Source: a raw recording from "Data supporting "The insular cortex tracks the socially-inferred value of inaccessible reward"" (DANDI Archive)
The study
The authors image the anterior insular cortex of male mice trained to link a cue with a milkshake reward. On separate days the reward is out of reach while three, one or no other mice can get it; each session is followed by innocuous and painful stimuli.

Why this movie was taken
It is one of many such recordings, not chosen for what it shows, so it may be uneventful. Awake wild-type C57BL/6J male Cage19-M1 (highest rank in its cage) is tested after a one-mouse exclusion session. A head-mounted one-photon miniscope images GCaMP7f (brighter when neurons are active) through a GRIN lens. Left: fluorescence. Right: dF/F of the same field against each pixel's 25th percentile in the clip, black -3.9% to white +47.9%. The clip is 59.7 s, starting 9.5 min into a 22 min recording; 200 frames, about 0.3 s each (3 raw frames averaged). Approximate events: unspecified 13.3 s; 2.0 g von Frey filament 14.9 s; unspecified 34.1 s; pinprick 52.9 s, leaving about 7 s after it. Scale not recorded; orientation uncertain. The stored movie was motion-corrected, 8-bit and apparently spatially filtered: dF/F is relative, and dark halos may be artefacts.

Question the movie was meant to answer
Does activity in this field change around pressure and pinprick, and if so where and when?

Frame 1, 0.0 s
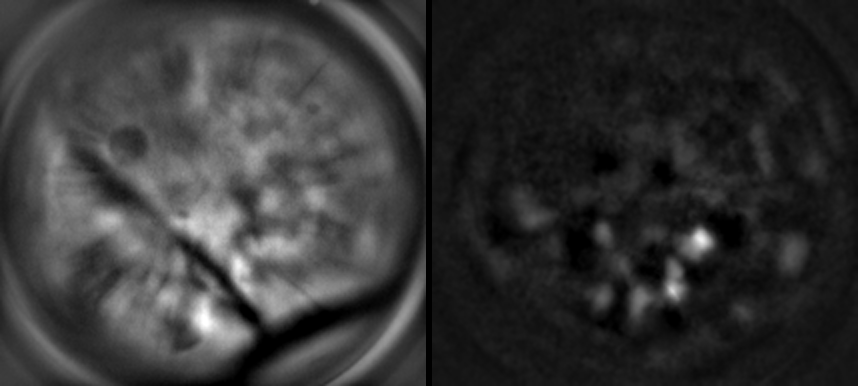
Neurons of the anterior insular cortex, a region that combines bodily, emotional and motivational signals, are being watched in an awake mouse through a GRIN lens. When a neuron fires, calcium enters through voltage-gated channels and binds GCaMP7f, which brightens quickly and fades over roughly a second or longer as calcium is cleared, so each flash reports recent spiking smoothed in time. A forked blood vessel crosses the field, dark because haemoglobin absorbs the light, and brighter tissue around it mixes in-focus cells with out-of-focus neuropil. In other work, insular neurons respond to touch and noxious input, usually as sparse, mixed subsets. Here a 2.0 g filament will probe pressure and a pinprick will probe pain, after a session in which this top-ranked male was excluded from reward.

About 13 s before the first marked event, the network is already active but sparsely so: two compact spots near the vessel fork stand well above their own baselines, with several weaker ones around them, while most of the field is quiet. These are probably single neurons or small overlapping groups firing spontaneously or with unrecorded behaviour. Any evoked response must therefore be judged against this ongoing activity; the dark patches beside active cells may be filtering artefacts rather than inhibition.

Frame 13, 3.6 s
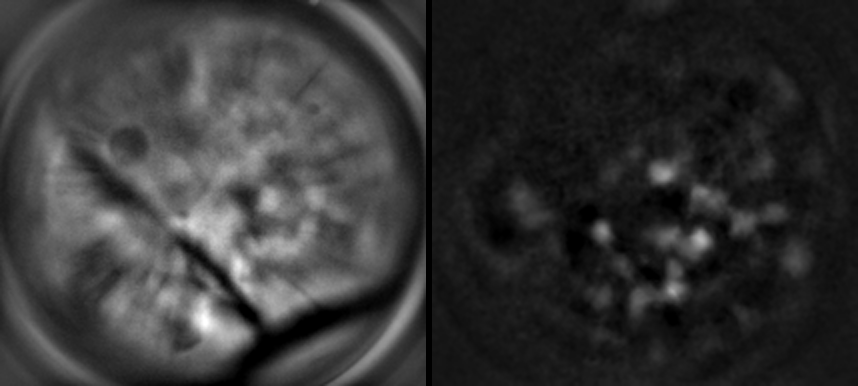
Before any marked event, the insular network is shifting which neurons are active rather than rising or falling as a whole. The cell that was strongest at the start fades gradually over the 3.6 s. GCaMP7f can lose half its signal in well under a second in other preparations (PMC10060165), so this cell may still be firing at a falling rate, but slow calcium clearance in these neurons would look the same. A cell beside the vessel brightens until about 1.8 s and then eases. From about 1.2 s a separate cell climbs steadily to become one of the brightest by 3.6 s, and from about 2.4 s a loose chain of neighbours on the side away from the vessel comes up. These rises take a second or more, which suggests accumulating spikes, and their staggered onsets argue against one shared input pulse.

The climbing cell sits where a dark patch lay at 0 s, so at least this patch was probably a quiet neuron below its own clip baseline rather than only the filtering artefact suggested earlier. The cause of its activation is unknown: internal cortical dynamics or unrecorded movement could both produce it.

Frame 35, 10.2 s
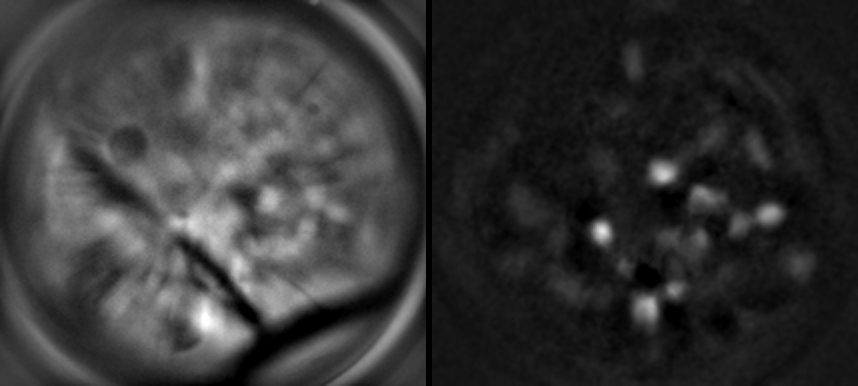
The insular network is still passing activity between small groups of neurons, all before any marked stimulus. A neuron at the far end of the chain, away from the vessel, brightens strongly by 4.8 s, peaks near 7.2 s and then eases. As it peaks, the cell beside the vessel, which had dimmed, rises again to its maximum near 9.6 s. By 10.2 s a neuron nearer the fork and the upper central cell have also brightened, the latter after fading for several seconds, so single cells fire in repeated episodes. Each episode rises within 2–5 s and then fades more slowly. A central pair, active from the start, goes on declining over about 6 s. Because most cells here fade at a similar slow pace, that decline may be calcium clearance after firing stopped as easily as dwindling firing.

This turnover suggests overlapping ensembles driven by local recurrence or unrecorded behaviour. The dark patch beside the neuron near the fork deepens as that cell brightens, which fits a filtering halo, though local inhibition remains possible. Strong activation here therefore needs no marked stimulus, and a later response must be time-locked to be convincing.

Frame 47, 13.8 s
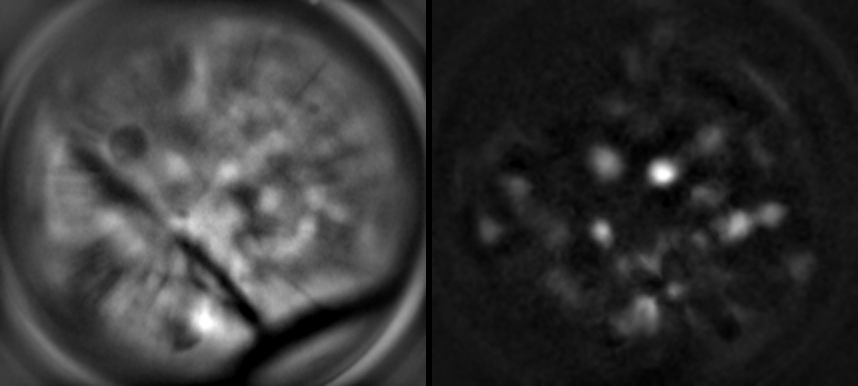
The insular network has handed its activity to a partly new set of neurons, and most of this began before the first marked event at 13.3 s. A broad, softer-edged cell next to the upper central neuron emerges from about 10.8–11.4 s and climbs for over 2 s. A chain neuron rises from about 12.0 s as its outer neighbour slowly dims, and two weaker cells across the vessel come up by 12.6 s. Such gradual, staggered ramps suggest sustained firing built by recurrent input or ongoing behaviour, possibly including arousal as the experimenter approaches. The cell beside the vessel and the one near the fork decline meanwhile, and the latter's dark patch fills in, again fitting a halo.

The upper central neuron starts a new climb at about 12.9 s and is still rising at 13.8 s, and a weak angular source near the fork comes up from the same moment. Both started slightly before the 13.3 s mark, so neither can be called a response unless the mark is late; fine streaks near the vessel also hint at slight tissue movement. The filament has not yet been applied.

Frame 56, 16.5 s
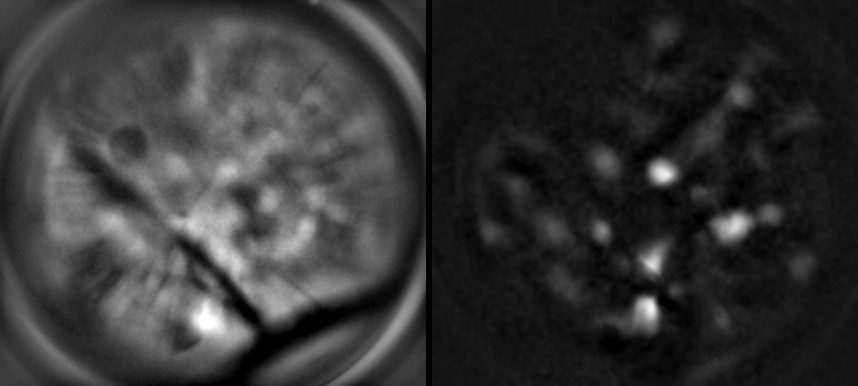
Some insular neurons become more active around the 2.0 g filament at 14.9 s, but only part of the change follows touch. The cell near the fork is the best-timed candidate: it has been fading, turns upward at 15.0 s, is clearly brighter by 15.3 s and peaks near 16.2 s. A neuron near the vessel's side branch and one across the main vessel then begin to brighten at about 15.9 s, roughly a second after the mark. That order could reflect sensory input spreading through local circuits, plus the time calcium takes to accumulate. By contrast, a distant neuron rises from 14.1 s, the angular source was already climbing, and the chain neuron continues its earlier rise, so touch cannot have started any of these.

The upper central and broad cells meanwhile fade, leaving a redistribution of activity. A uniform rise across the field could not be seen, because the stored frames keep an almost constant mean brightness. A darkening vessel between two brightening flanks, and faint arcs at the lens edge, suggest that slight movement or filtering contributes. Touch, a withdrawal movement and ongoing ensemble turnover therefore remain possible after one trial.

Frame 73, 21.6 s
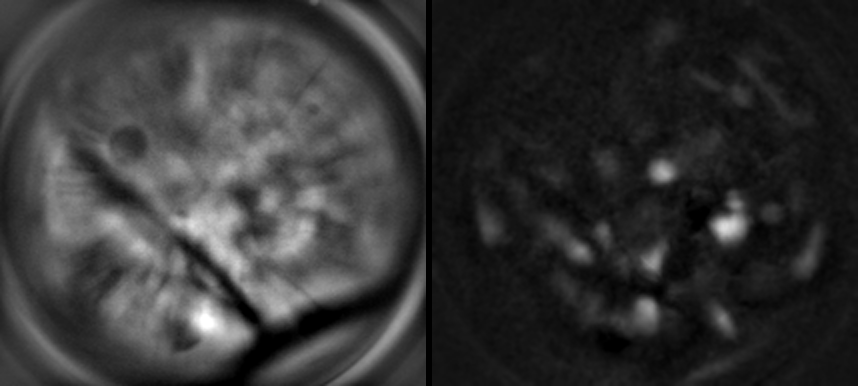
The ensemble active around the filament is winding down while other insular neurons take over, so the local touch-timed activation is not sustained. The fork cell fades steadily together with the angular source and the upper central neuron. They decline at similar slow rates, as active cells here have done since the start, so calcium clearance could account for much of it; falling drive or arousal may add to it.

Two neurons that began about a second after touch keep rising: the side-branch neuron to about 18.6 s, and the cell across the vessel until about 19.8 s, after which it stays up. A neighbour of the chain neuron emerges later, from about 17.1 s, peaks near 18.9–19.5 s and then eases slightly. The chain source itself dips until 19.5 s and changes outline, then becomes the strongest signal by 21.6 s, which suggests overlapping cells trading activity. Onsets spread from one to five seconds after touch fit recurrent recruitment or behaviour better than one direct sensory volley.

Elongated bands near the lens edge and thin streaks that strengthen by 20.7 s probably include tissue movement, so I would not count them as recruited cells. The dark patch deepening beside the chain source again fits a halo.

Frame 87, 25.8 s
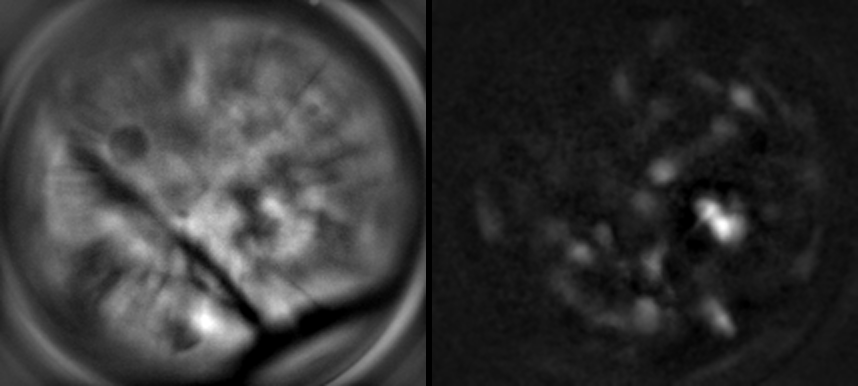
The insular network concentrates its activity in one local cluster about 7–11 s after the filament and with no new marked event, so this looks like ongoing ensemble dynamics rather than delayed touch coding. The chain source brightens further to about 23.7–24.3 s and stays strong while its small outer neighbour fades. A second neuron on its vessel-facing side appears by 23.7 s and climbs for 2 s to nearly match it, which suggests sustained, accumulating spiking, perhaps through recurrent excitation or shared behavioural drive. A thin line extending from this cell by 25.2 s could be a calcium-filled process, though movement can also draw such lines.

The new cell rises partly within the dark patch I attributed to a halo; that patch probably also included a quiet neuron.

Elsewhere, a distant neuron strengthens by 23.1–23.7 s, and a cell near the vessel's side branch dips, then recovers by 24.3–25.2 s. The fork cell and the upper central neuron keep fading, as do the bands at the lens edge, which may reflect tissue settling.

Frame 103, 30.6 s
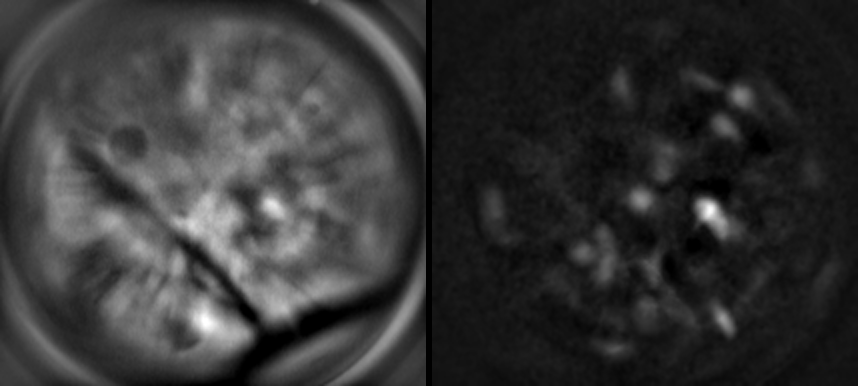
The insular network keeps its strongest activity in the same local cluster but passes the lead between two neighbouring neurons, still with no marked event. The vessel-facing cell overtakes the chain source by 26.7 s, peaks around 27.3–28.2 s and remains bright, while the chain source fades throughout. Since the partners diverge, a shared input rising and falling cannot explain both; the leading cell is probably driven by recurrent excitation or its own behavioural input. The thin line beside it persists near the soma and weakens as the cell eases, modestly favouring a calcium-filled process over movement.

A similar exchange occurs centrally: one neuron, already brightening gradually when this interval begins, continues to climb until about 30.0–30.6 s as its upper neighbour dims, and a weak source appears beyond that neighbour by 29.1 s. A ramp this long suggests slowly accumulating spikes rather than one burst. Across the vessel, an elongated source emerges slowly from 28.2 s. The side-branch cell and a distant neuron both dip near 27.3 s and recover by 29.1 s, suggesting shared input or a slight focus shift. None of this is time-locked to touch.

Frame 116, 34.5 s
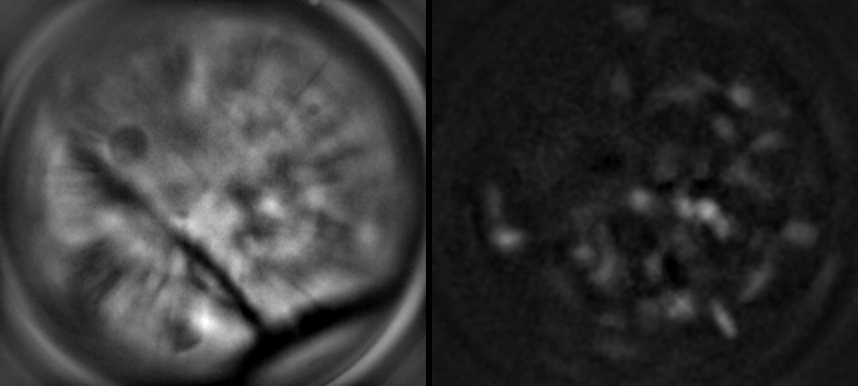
The insular network is dispersing its activity from the dominant cluster, and much of this precedes the unspecified event at 34.1 s. The leading vessel-facing cell fades over about 4 s as firing dwindles or calcium clears, while a neighbour still nearer the vessel emerges by 31.8–32.4 s and strengthens through 33.9 s. Activity thus again passes between adjacent cells, as local recurrence could produce. The dark patch beside the fading cell weakens with it, which fits a halo.

Across the vessel, a compact source at the end of the elongated one strengthens from 31.5 s until about 33.9 s, so it is probably a separate neuron with its own time course. An elongated neuron farther out from the cluster also rises from about 33.0 to 33.9 s, ahead of the event, and then eases.

Three changes bracket the event. A distant neuron near the lens edge and a source on the outer side of the cluster both turn upward at about 33.9 s and are clear by 34.5 s, in raw fluorescence too; a source near the fork has been brightening since about 33.3 s. The first two are the better-timed candidates, but such onsets also occur without events, and this event is unidentified.

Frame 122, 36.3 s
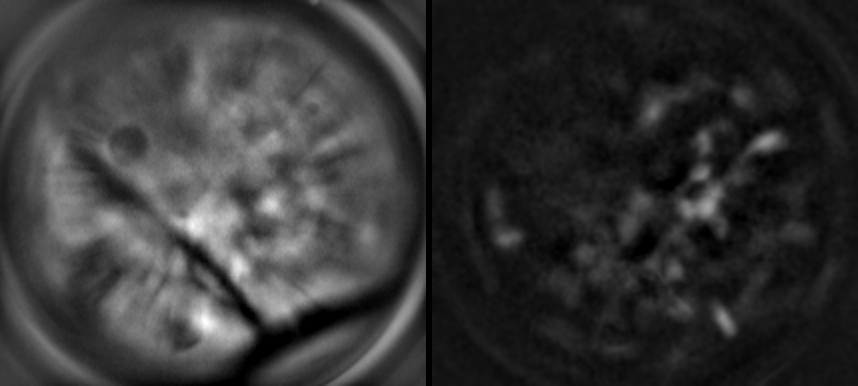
The insular network recruits several neurons in the 2 s after the unspecified event at 34.1 s, the densest group of onsets near a marked event so far, though still local and staggered. Two of the most substantial onsets are along the vessel: the neuron beside it, quiet until now, and its neighbour toward the fork both start rising between 34.5 and 34.8 s and keep climbing to 36.3 s. A neuron just outside the central cluster also emerges by 34.8 s and another beyond it by 35.1 s; both strengthen until about 35.7 s. An upper source brightens from 35.4 s, and an elongated neuron farther out, which had eased, climbs steeply again from 35.7 s. Several starts within about a second of the event would fit a shared input followed by local spread, or unfolding behaviour.

The distant neuron near the lens edge eases after 34.8 s but stays above its earlier level, while the compact central cell dims. The active core persists, so activity is partly redistributed.

Thin links between sources could be calcium-filled processes, but vessel contrast and its bright flanks also sharpen, so movement or a focus shift probably contributes. With the event unidentified, a sensory response remains only possible.

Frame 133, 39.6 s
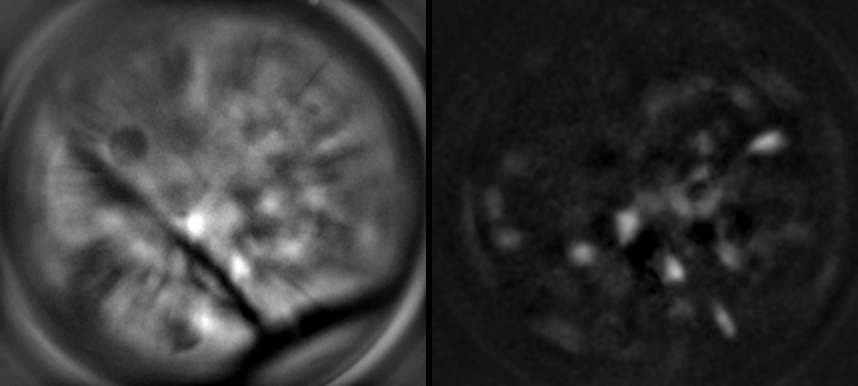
The insular network shifts its activity from the central cluster to neurons along the vessel, about 3–5 s after the unspecified event. The cell beside the vessel continues the climb it began soon after the event and is still rising at 39.6 s; its neighbour toward the fork, which began with it, peaks near 38.4–38.7 s and then eases. Both brighten in raw fluorescence too. A compact neuron across the vessel strengthens mainly from 38.4 s, and another below the cluster emerges by 38.4–39.0 s. The first pair's long ramps from nearly shared onsets suggest a common trigger followed by accumulating spikes, while the later cells fit recurrent recruitment or behaviour.

The cluster dims after 36.9 s into a faint ring, probably several cells firing less or clearing calcium, while the outer elongated neuron stays active despite a dip near 39.0 s. Its thin link to the cluster disappears while its soma stays bright, leaving a calcium-filled process uncertain.

The dark patch beside the vessel cell again fits a halo, but the one below the cluster deepens as the cluster dims, so reduced firing there, or a halo from the emerging neighbour, is possible.

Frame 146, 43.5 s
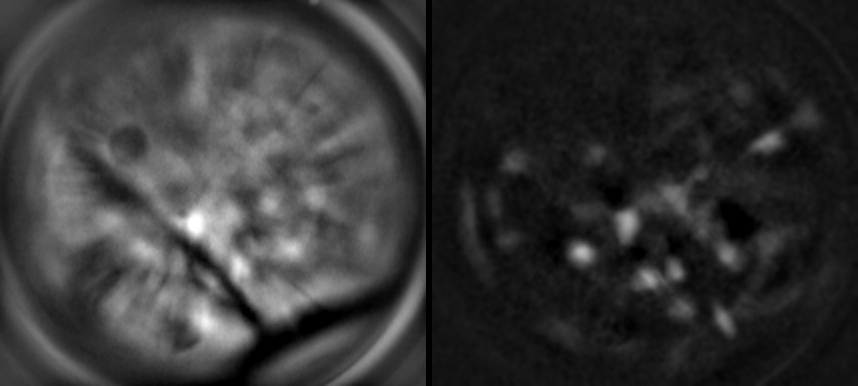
The insular network keeps a scattered set of neurons active 5–9 s after the unspecified event, changing membership without a shared surge. The compact neuron across the vessel climbs over several seconds to become the strongest by about 42.3–43.5 s, probably through sustained spiking. The vessel cell holds and then eases slightly, its neighbour toward the fork fades, and the outer elongated neuron declines after 40.2 s. The neuron below the cluster peaks near 40.8–41.4 s. Weak sources in the upper field and beyond the elongated neuron appear by 42.9–43.5 s. These mismatched time courses favour local ensemble turnover over one common drive.

A new source at the vessel's edge starts from about 39.9–40.5 s and strengthens steadily to 43.5 s, gaining raw fluorescence as well, so it is probably a neuron; the dark vessel beneath lowers its baseline and exaggerates its relative size. Curved bands elsewhere suggest movement.

The dark patch beside the vessel cell shrinks as the neighbour toward the fork fades and the new source brightens, which still fits overlapping halos. Another patch, outside the cluster, enlarges over the interval where neurons had earlier been active; calcium clearing, reduced firing or a halo could each contribute, and inhibition is unproven.

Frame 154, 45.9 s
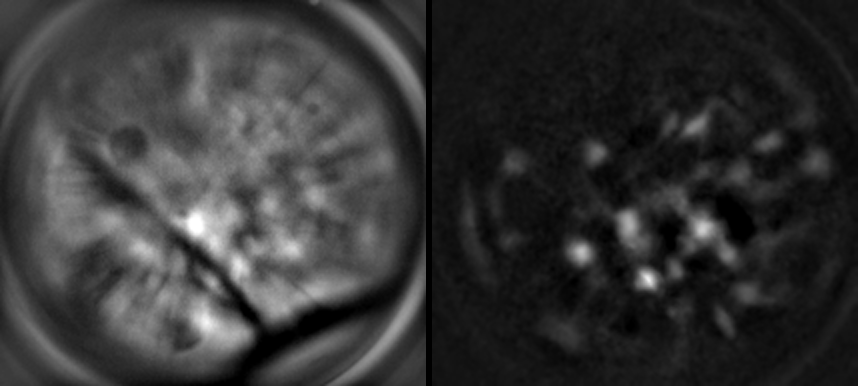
The insular network reignites its central cluster and recruits more outlying neurons, 10–12 s after the unspecified event and about 7 s before the pinprick, so no marked stimulus explains it. A cluster neuron beside the large dark patch becomes distinct by 44.4 s and climbs to 45.6–45.9 s, when it is among the brightest; this ramp suggests accumulating spikes. The source at the vessel's edge keeps strengthening alongside it and is the brightest signal by 45.9 s, while its neighbour toward the fork goes on fading. A continuous climb of about 6 s over one compact spot supports a neuron with sustained firing there, rather than movement of the vessel.

Farther out, a neuron above the cluster appears at about 44.7–45.0 s and is clear by 45.6 s, another near the lens edge rises from 44.7 s, and weaker sources join around them and below the cluster by 45.6–45.9 s. These staggered onsets fit recurrent recruitment or a behavioural change such as movement or arousal, neither recorded here.

A new dark gap on the cluster neuron's vessel-facing side deepens as it brightens, fitting a halo. Activity is thus rising before the pinprick, which raises the bar for calling later increases pain-evoked.

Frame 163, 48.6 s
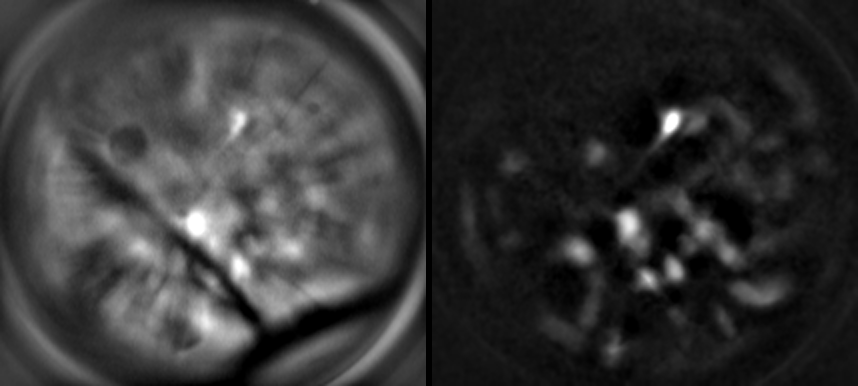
An upper insular neuron enters strong, sustained activity with no marked event, starting more than 6 s before the pinprick. It was faint beside the neuron that appeared at 45.0 s, then climbs steadily to 48.6 s to become the strongest change in the field, in raw fluorescence too. A rise this long suggests accumulating spikes, from repeated bursts or a sustained input. A tapering extension toward the vessel brightens with its soma by 46.8–47.7 s, so it is probably a calcium-filled proximal dendrite, a stronger case than the earlier thin lines. Near the soma the extension keeps brightening to 48.6 s with the cell; its faint outer part levels off from about 47.4 s, where signal is too weak to judge whether calcium clears faster.

The neuron's neighbour fades meanwhile, as do the cluster neuron and outlying upper sources. Near the fork, one of two adjacent neurons dims from 46.5 s as its partner rises, and the vessel cell strengthens clearly. These opposite changes again indicate local turnover, not common arousal alone. A growing crescent near the side branch and streaks across the vessel probably include movement.

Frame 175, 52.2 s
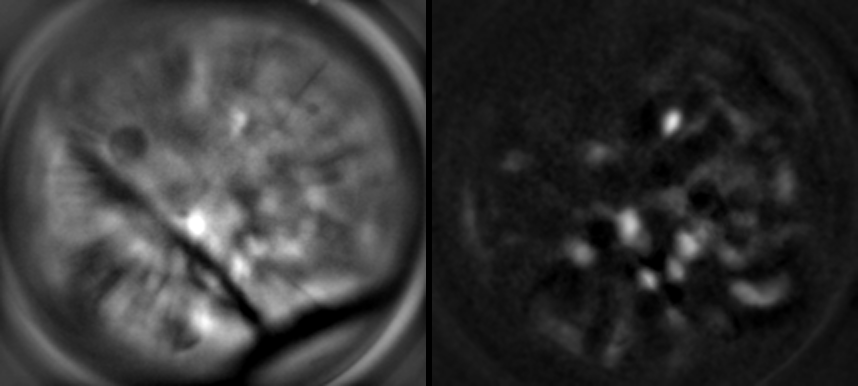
The insular network is mostly winding down before the pinprick, but one neuron turns on shortly before the 52.9 s mark. On the vessel-facing flank of the fading cluster neuron, a source starts to brighten at 51.3 s, is distinct by 51.6 s and strong by 52.2 s, so it is probably a separate neuron starting to fire. Its onset precedes the mark by about 1.6 s. Local recurrence or the experimenter's approach could drive it, and because event times are approximate, an early contact cannot be fully excluded. Any further climb after the pinprick must be read as continuing this rise. A weaker neuron toward the lens edge also rises until about 51.0 s, so recruitment has not stopped elsewhere.

The upper neuron dims slowly over the 3.6 s, at a pace typical of the active cells here, so its firing may be tapering or already over. Its probable dendrite fades faster than the soma, near and far parts alike, which fits quicker calcium clearance in thin processes, although a shrinking halo or blur could contribute. The vessel cell and the pair near the fork ease. The large dark patch beside the cluster shrinks to a rounder spot as its neighbours dim, fitting a partial halo. The crescent persists, perhaps from displaced tissue.

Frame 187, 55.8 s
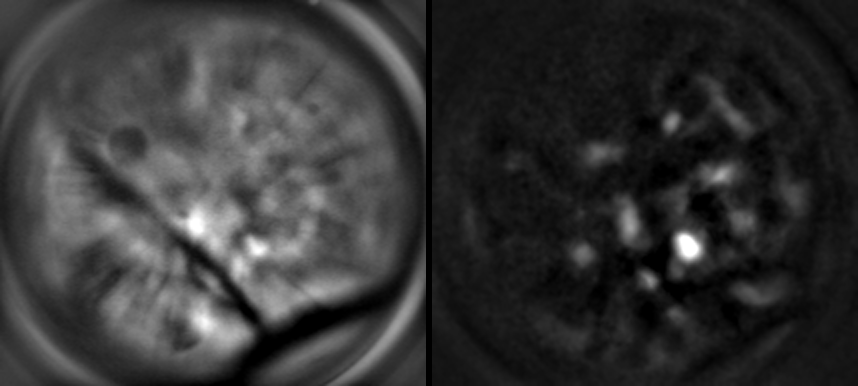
One insular neuron dominates around the pinprick at 52.9 s, but its activation began beforehand, so pain may have boosted its firing without starting it. The cell on the cluster's vessel-facing flank is already bright by 52.8 s, pauses until 53.4 s, then climbs again from 53.7 s and continues in raw fluorescence to about 55.8 s. The renewed climb, about a second after the mark, would fit nociceptive or arousal input adding spikes. However, the pause coincides with dark streaks deepening across the tissue and a shift at the lens edge, so movement may have interrupted one continuous rise.

Elsewhere the upper neuron, vessel cell and fork pair keep dimming; only local changes can be judged, because the stored frames hold their mean brightness constant. A neuron beyond the large dark patch brightens briefly at 54.0 s, then rises strongly from 55.2 s, and a cell toward the lens edge comes up modestly between 53.4 and 54.6 s. The two early rises are within two seconds of the mark and could be evoked, but they are small and fall in the moving period. The later one favours recurrent recruitment or behaviour over a direct sensory volley.

That movement, the strongest disturbance of the clip so far, may be a withdrawal, which confounds pain with motor activity.

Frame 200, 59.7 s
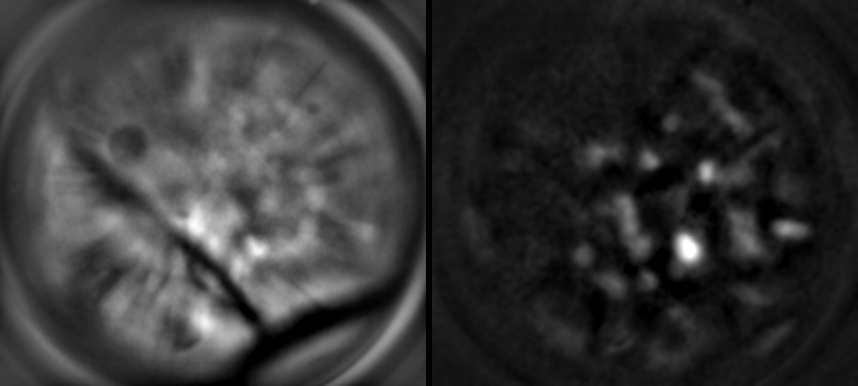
The dominant insular neuron stays bright to the end of the clip, about 7 s after the pinprick, while a second, staggered set of neurons joins it. The relative signal is clipped at display white, but raw fluorescence shows that the climb has ended: the cell holds until about 57.3 s and then eases, losing roughly a fifth of its rise by the end. That decline is slower than the upper neuron's was after its own peak, so some firing probably continues at a falling rate.

An elongated neuron toward the lens edge emerges at 57.0 s and is clear by 57.6 s, in raw fluorescence too. Beyond the large dark patch, the neuron that came up after the pinprick fades, as a compact neighbour brightens from 57.6 s, peaks near 58.2–58.5 s and then roughly holds. Weaker cells join outside the cluster, in the upper field and beside the vessel. Onsets 4–5 s after the mark fit recurrent recruitment, arousal or behaviour better than direct nociceptive input. A thin line running outward from 57.6 s may be a dendrite, but sharpening radial streaks suggest a focus shift.

Overall, activity changes locally around both stimuli, but ongoing turnover and single trials leave pressure or pain coding unproven.

